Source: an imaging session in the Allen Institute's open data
# Inhibitory neurons of visual cortex that fall quiet in front of drifting stripes

Inhibition in the cortex is expected to rise with sensory drive. In the primary visual cortex of this resting mouse, most inhibitory neurons did the opposite. They were busy in front of an empty grey screen, and moving stripes turned them down. Fast stripes suppressed four cells in five, and a majority at every depth examined. A similar share were excited during twitches that rocked the running wheel by only a millimetre or two.

The strangest result concerns what happened when the stripes disappeared. Fast motion pushed the cells lowest, yet they made up most of the loss within a second. Slow motion suppressed them less, yet a second later their average activity had not recovered at all. The depth of the suppression and its persistence depended on speed in opposite ways, which hints at two separate processes.

## The cells and the experiment

The upper layers of the cortex contain several families of inhibitory neuron. Parvalbumin (PV) cells inhibit the bodies of excitatory neurons and generally follow the activity around them. Somatostatin (SST) cells inhibit dendrites and favour large, strong stimuli. VIP cells mainly inhibit SST cells and are inhibited by them in return. The Lamp5 and Sncg families make up most of the rest.

Other work leads one to expect mostly excitation from a mixture of these cells. Among molecularly identified neurons, PV and SST cells that responded to gratings were almost exclusively excited, VIP and Lamp5 cells were mixed, and only Sncg cells were almost exclusively suppressed (Bugeon et al., 2022, Nature). High-contrast gratings that fill the screen suppress many VIP cells but rarely SST cells (Millman et al., 2020, eLife).

Here a six-month-old female mouse expressed the calcium indicator jGCaMP8s in inhibitory neurons of all families, which cannot be told apart in this recording. Two-photon imaging followed eight planes, 40 to 320 µm deep, from layer 1 to about the bottom of layer 2/3. They held 389 cells, once 72 probable second images of the same cells were set aside. Activity is given as ΔF/F, the percentage change in a cell's fluorescence from its baseline.

The mouse had no task. For an hour it watched 1,092 gratings, patterns of broad stripes drifting in one of eight directions for 2 s, separated by 1 s of grey. In a contrast series the stripes drifted at one cycle per second (1 Hz) and ranged from 5 to 80% contrast. In a speed series they had 80% contrast and drifted at 1 to 15 Hz. The stripes never stood still and all had the same width, so speed cannot be separated from the rate of flicker. Each series ran twice, with six minutes of grey at mid-session, and 28 scattered blank trials served as the reference. The logged stimulus times were 20 s early and have been realigned using the cells' responses. The order of the contrasts, speeds and directions was also inferred from the responses.

The mouse never really ran. It shifted and fidgeted for about 11% of the time and advanced less than half a metre overall. What follows describes a stationary animal.

## Gratings suppress the majority

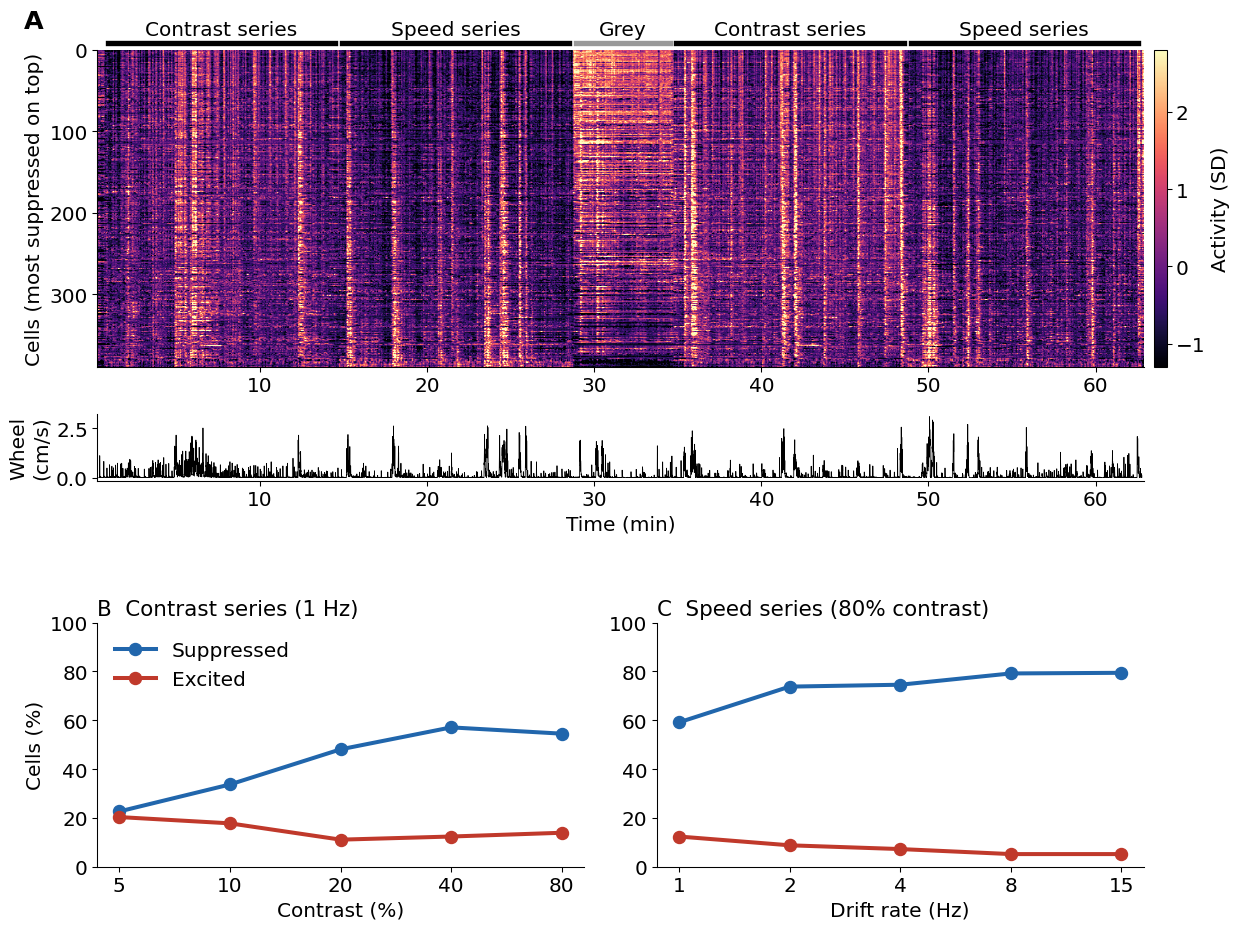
The effect is visible in the unaveraged record. In panel A each row is a cell, and the grey interlude stands out as a bright block. The thin bright columns elsewhere mostly coincide with movements of the wheel.

Panels B and C count the cells whose activity in the last second of a grating differed reliably from blank trials. At 5% contrast the population was balanced, with 23% of cells suppressed and 20% excited. Suppression spread as contrast rose and levelled off at 40% contrast. A slow, high-contrast grating suppressed 222 cells (57%) and excited 53 (14%). Fast gratings, at 8 and 15 Hz, suppressed 309 cells (79%) and excited only 20 (5%). The suppressed share was between 70 and 86% in every plane. Among the 258 brightest cells, the median cell body lost about a quarter of its own fluorescence during a fast grating.

The result held throughout the hour. Of 266 cells suppressed by fast gratings in the first half of the session, 263 were again below their blank level in the second. The mouse fidgeted less during the fastest gratings, but this does not explain the fall: on trials without wheel movement, 344 cells dropped below their level just before the grating. Glow from the surrounding mesh of fibres, the neuropil, affects the exact count. With none of it subtracted, 96% of cells appeared suppressed, and with all of it subtracted, 67%. Even deliberate over-subtraction left 54%.

Suppression by contrast is the known signature of VIP and Sncg cells, and they are probably among these neurons. But those families are a minority of inhibitory cells, so they are unlikely to supply four-fifths of a sample reaching 320 µm. Either the labelling strongly favours them, or PV, SST or Lamp5 cells were being suppressed as well.

## Slow stripes excite some cells at first, fast stripes hardly any

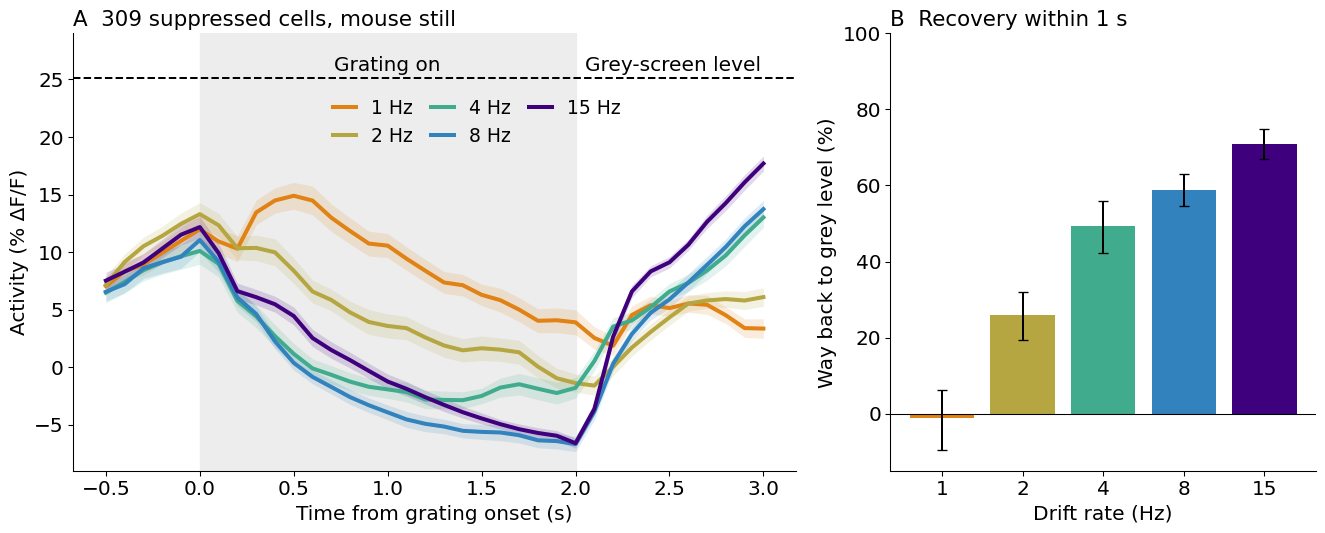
Panel A follows the suppressed cells through a trial while the mouse was still. They start well below their grey-screen level, because one second between gratings is too short for full recovery.

A slow grating often began with a rise. At 1 Hz, 170 of all 389 cells (44%) rose above their preceding level, typically peaking at 0.5 s. Many were still climbing back from the previous trial, however, and only 94 (24%) also reliably exceeded their level at the same moment of a blank trial. These cells, found at every depth, gave a true onset burst. It faded in about three-quarters of them, although about half were still excited in the grating's last second.

Nearly half of the bursting cells were suppressed by fast gratings, so the sign of a cell's response can depend on speed. A clear reversal within one grating was rare. Of 52 cells that rose and were then suppressed by the same slow grating, fewer than ten had climbed reliably above their blank level.

Fast gratings produced almost no burst. Only 9 cells rose, and 252 had already fallen by about 0.3 s after onset. Of the five speeds, the slowest left 333 cells (86%) most active.

A plausible reading is that many cells receive two influences. One is an excitation that prefers slow motion and weakens as the grating continues. The other is a suppression that starts quickly and still works at 15 Hz. Fast motion would remove the first and expose the second. Studies with brief stimuli would give more weight to the burst, and Bugeon and colleagues did use gratings lasting only 0.5 s, which were also finer and confined to a patch. Duration cannot be the whole difference, however. At their drift rate of 2 Hz, 185 cells here were already suppressed between 0.3 and 0.8 s.

## The deepest suppression is the quickest to lift

When a 15 Hz grating ended, the suppressed cells began to rise within 0.2 s. Within one second they had covered, on average, 71% of the way back to their grey-screen level (panel B above). Recovery was 59% after 8 Hz, 49% after 4 Hz and 26% after 2 Hz. After 1 Hz it was −1%, and the same slow grating in the contrast series gave a similarly poor 7%.

That standstill is an average of opposite movements. After fast gratings, 96% of the suppressed cells rose. After slow ones about a quarter rose, covering only some 30% of the way back, while another quarter, which the grating had held down least, sank further. Individual cells behaved the same way in both halves of the session.

The cells did not rise more after fast gratings merely because they had fallen further. The curves cross, so that the cells ended up more active after the stimulus that had suppressed them most. Late in the gap, 254 cells (65%) were more active after 15 Hz than after 1 Hz, and only 20 showed the reverse. In 175 cells, both the lower level during the fast grating and the higher level after it were individually reliable. The difference appeared in both halves of the session and survived full removal of the neuropil signal (61% recovery against 1%), although it was then reliable in only about 40% of cells. A sluggish indicator would smooth these curves but could not by itself reverse their order.

Blank trials show the rest of the recovery. After slow gratings of at least 20% contrast, the cells needed about 2.8 s to regain their grey-screen level. After gratings of 4 Hz or more they needed about 2.0 s. These times rest on only 14 and 7 trials. VIP cells are known to ramp up when an expected image is omitted (Garrett et al., 2020, eLife), and the climb during blanks here looks similar. It needs no appeal to expectation, though, because the cells stayed active through six minutes of unbroken grey.

The mechanism is a matter of guesswork. Slow stripes may drive the visual pathway hard enough to adapt it, leaving less background excitation for the next few seconds. They may also leave an afterimage that goes on acting as a weak pattern, whereas fast stripes would average out and leave none. A rebound from inhibition could add to the quick rise after fast stripes. Gratings can also dim cells through changes in blood flow (Yogesh et al., 2025, eLife), which may add to the lingering dip. Whatever the cause, the signal from these cells in front of a grey screen depends on the speed of what was there a second earlier.

## The excited minority does not mirror the suppressed majority

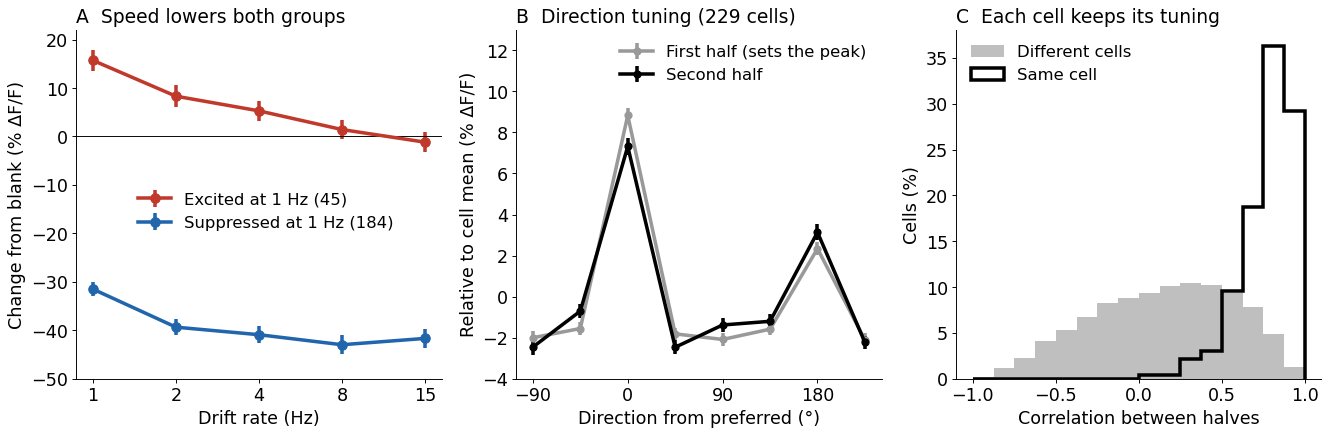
The obvious source of suppression is another inhibitory cell. In the standard scheme, gratings drive SST cells, which silence VIP cells. If that were the main process here, the excited cells should be most active when the others are most suppressed.

Contrast fits this scheme loosely. Cells excited by slow gratings in the first half of the session responded, in the second half, with about 8% ΔF/F at the lowest contrast and 13% at the highest, while the suppressed cells sank further. Speed does not fit. As panel A shows, the average response of 45 such cells fell from 16% at 1 Hz to about zero at 8 and 15 Hz (about 6% with the neuropil fully subtracted), just where their neighbours were most suppressed. Nor does the excited group explain the lingering suppression after slow gratings, since it returned close to its own resting level within a second.

The group was not uniform. Fast gratings suppressed about a third of the cells that slow gratings excited, and still excited another third, which made up most of the 20 cells excited by fast motion. The most striking of those 20, lying 240 µm deep, all but ignored 1 Hz gratings and rose by 115% ΔF/F at 15 Hz. But only 3 of them remained reliably excited without neuropil subtraction, so some may be artefacts of a dimming background.

A handful of powerful cells, or cells below the imaged depth, could still impose the suppression. The simpler guess is that the majority lose excitation. Mouse visual cortex behaves as an inhibition-stabilized network, in which inhibitory firing depends heavily on recurrent excitation (Sanzeni et al., 2020, eLife). In such a circuit, excitatory and inhibitory cells can fall together. Quieter inhibitory cells therefore need not mean that their excitatory neighbours were released, and those neighbours were not recorded.

## Each cell keeps a modest preference for direction

The suppression was widespread, but cells still distinguished one grating from another. For slow, strong gratings, direction reliably affected 330 cells (85%). In 307 cells it did so even after allowing for the population average and the local neuropil. The effect was modest, accounting for a median 10% of a tuned cell's remaining trial-to-trial variation. Often the preferred direction was merely the least suppressive: 65% of all cells averaged below their blank level even for their best direction of slow motion.

These preferences were stable (panels B and C above). Among 229 cells tuned in the first half, tuning curves measured about 34 minutes apart had a median correlation of 0.81, against 0.17 between different cells. Half kept exactly the same best direction, where chance would give 17%. Another 17% switched to the opposite direction, which has the same stripe orientation and forms the second peak in panel B. Across all tuned cells, the two halves agreed about as well as random halves of the trials (0.76 against 0.80), so there was no clear drift. Each cell's profile across contrasts and speeds was similarly steady, with a median correlation of 0.85.

Preferences were unevenly distributed. One direction was best for 34% of tuned cells and its opposite for 18%, where an even spread would give 12.5% each. This axis is probably horizontal, although the absolute directions could not be confirmed. Weak but lasting tuning is what one would expect if each cell pools many excitatory neighbours with a slight, fixed bias.

## A twitch recruits almost everyone

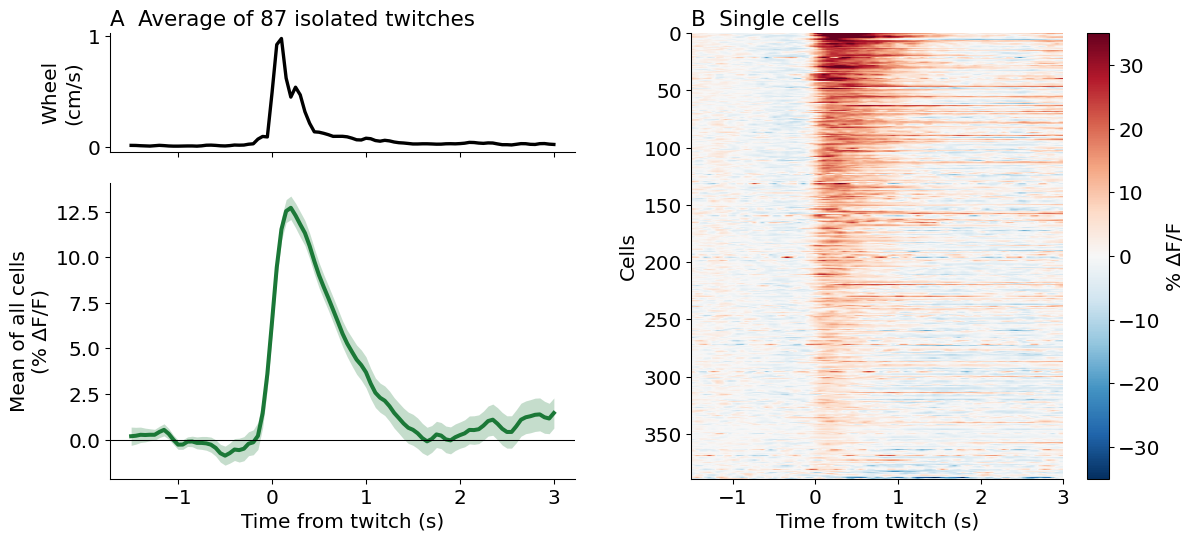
The resting mouse often made a single brief movement. In 87 well-isolated cases, it typically lasted a quarter of a second and rocked the wheel back and forth by less than 2 mm, or 3 mm of travel in all. During these twitches activity rose in 333 cells (86%) and fell in only 4. The population peaked at 13% ΔF/F after 0.2 s, was halfway down by 0.7 s and was back at rest by about 1.5 s. That peak is roughly as large as the average suppression caused by a slow, high-contrast grating.

Displacement of the brain is an unlikely explanation. It should brighten some cells and dim others, and stop when the movement stops. This signal was overwhelmingly positive and outlasted the movement. With the neuropil fully subtracted, 250 cells still rose and 12 fell. The eight twitches made in front of the grey screen produced a response of about the usual size, so the effect does not require stripes sliding across the retina.

Longer bouts of fidgeting raised activity in 369 cells (95%), by 29% ΔF/F on average across the population. That exceeds the average fall of 22% caused by fast gratings. Movement did not abolish the visual effect, however. During bouts, the suppressed cells sat at 58% ΔF/F with faint gratings and 24% with gratings of 4 Hz or more, compared with 17% and −4% at rest, although only 35 such trials fell within bouts. How strongly a cell answered a twitch was unrelated to how strongly gratings suppressed it (correlation 0.03).

Running is known to raise the activity of VIP, SST and PV cells during visual stimulation (Pakan et al., 2016, eLife). This mouse shows that a far smaller movement accompanies a similarly broad recruitment. A fast motor-related or arousal signal, perhaps carried by acetylcholine or by long-range cortical axons, is a likely source. Without pupil measurements, movement and arousal cannot be separated.

## Hardly any cell is indifferent

A search for sustained excitation would have classed most of this population as unresponsive. Counting suppression, onset bursts and after-effects, 386 of the 389 cells varied reliably with what was shown. With all neuropil signal removed, 370 (95%) still did. The other 19 were faint, standing out from their surroundings far less than the rest, so they are better described as poorly measured than as unresponsive. Cells that never brightened enough to be detected would be missing from this count.

This near-universal involvement probably follows from the cells' resting activity. A neuron that is already firing can register a loss of input as readily as a gain. In this one mouse, the inhibitory cells of the upper cortex kept up such a background, which rose with small movements and fell with strong drifting patterns. Whether the same holds in a running animal, and which families of cell recover slowly, this session cannot say.

